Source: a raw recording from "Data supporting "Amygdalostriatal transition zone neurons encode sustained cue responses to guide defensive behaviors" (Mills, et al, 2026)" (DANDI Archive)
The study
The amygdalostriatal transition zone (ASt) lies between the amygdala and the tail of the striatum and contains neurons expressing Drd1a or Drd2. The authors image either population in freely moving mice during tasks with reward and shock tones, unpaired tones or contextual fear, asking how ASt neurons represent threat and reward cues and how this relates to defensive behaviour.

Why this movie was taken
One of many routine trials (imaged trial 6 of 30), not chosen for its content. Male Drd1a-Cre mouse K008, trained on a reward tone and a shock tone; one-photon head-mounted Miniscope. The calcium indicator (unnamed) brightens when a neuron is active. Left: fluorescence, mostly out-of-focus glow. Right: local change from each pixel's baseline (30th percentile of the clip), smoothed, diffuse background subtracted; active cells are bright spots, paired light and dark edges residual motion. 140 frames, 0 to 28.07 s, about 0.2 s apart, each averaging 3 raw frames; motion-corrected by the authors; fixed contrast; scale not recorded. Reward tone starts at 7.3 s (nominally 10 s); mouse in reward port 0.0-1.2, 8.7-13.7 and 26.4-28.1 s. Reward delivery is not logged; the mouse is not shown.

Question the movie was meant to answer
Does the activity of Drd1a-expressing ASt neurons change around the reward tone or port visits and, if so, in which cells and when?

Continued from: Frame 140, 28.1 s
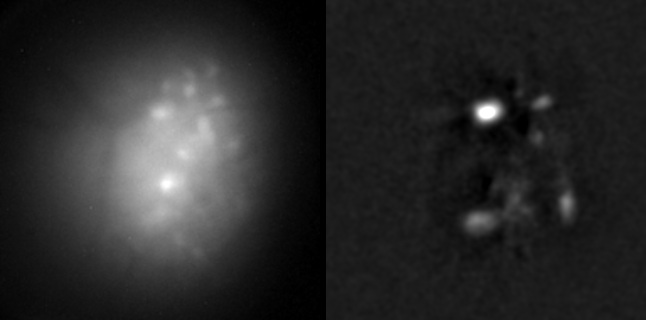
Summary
Drd1a-expressing ASt neurons, probably mostly spiny projection neurons, probably stay quiet until enough excitatory input converges. Spiking then opens calcium channels, and calcium clearance and indicator kinetics draw each burst out, with half-times of about 1 to 2 s. From 0.0 s, several cells fade from earlier activity. The edge neuron takes about 5 s to halve until about 10 s, so it probably keeps firing. A flank neuron switches on at about 6.7 s, before the 7.3 s tone. A far-end neuron follows at 8.1 to 8.3 s and peaks at 9.1 s; a third neuron rises from 10.3 s and peaks at 10.9 s during port occupancy. Both fade through port exit and are near baseline by 17.6 s. The population then stays near rest until 24.2 s, when two neurons, or small groups, rise together and peak at 25.0 s before clearing. A weaker flank source climbs slowly from about 25.2 s. After port entry at 26.4 s, one member of the pair rises again, peaking at 27.5 s at about 1.6 times its first peak while its partner keeps fading, and another small source emerges by 28.1 s. Tissue motion accompanies these later onsets, but the main signals remain when the displacement is undone.

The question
The movie answers this partly. Activity changes around the tone and port visits, but in a few cells at different times. After tone onset, only the far-end neuron clearly switches on (8.1 to 8.3 s), before port entry; its calcium is already falling from 9.1 s, 0.4 s after entry. The third neuron rises inside the port (10.3 to 10.9 s). The pair rises about 2 s before the last entry (24.2 to 25.0 s), and one member bursts again about 0.8 s after it (27.3 to 28.1 s). The two port exits recruit no visible cell, nor does the tone's nominal end. The flank neuron's pre-tone burst (6.7 s), while the tracked body was still, shows that activity also arises without these events. Another recording from this mouse, in a context without logged stimuli, shows about a dozen bursts in 60 s, against about eight in 28 s here. In dorsolateral striatum, single neurons respond to actions with little reliability (PMC11057506). One trial therefore cannot establish cue or reward coding.

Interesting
1. The pair may be a recurring ensemble, but the evidence is weak. At 0.0 s a source was already elevated at one of the two sites, but the strong far-end source then lay more than half a cell-sized spot away from the other and is probably a neighbour. Shared input to the pair at 24.4 s is plausible; confidence that it recurs is low. Sparsely labelled striatal neurons show low, distance-independent pairwise correlations (PMC11057506). Cell extraction and pairwise correlations across all 30 trials, against shuffled timing, would test it.

2. The pair rose and peaked with a large tissue displacement and a brief, field-wide rise in glow, while body tracking recorded no locomotion; the fastest movement followed, from 25.2 to 26.6 s. It could reflect a head movement or preparation for the approach. Sideways motion is excluded as the source, because the signals survive realignment and outlast the displacement; a small focus contribution is not. I am confident of the timing, not the cause. Head accelerometry, with a calcium-independent reference signal, would separate these.

3. One member rose again while its partner kept clearing calcium. Shared input may therefore be conditional, with one cell also receiving separate drive related to port entry or reward. Confidence is moderate to high that the signals diverged and low on mechanism; an overlapping neighbour is possible. Two-photon imaging could resolve the sources, and rewarded versus omitted-reward entries could test the drive.

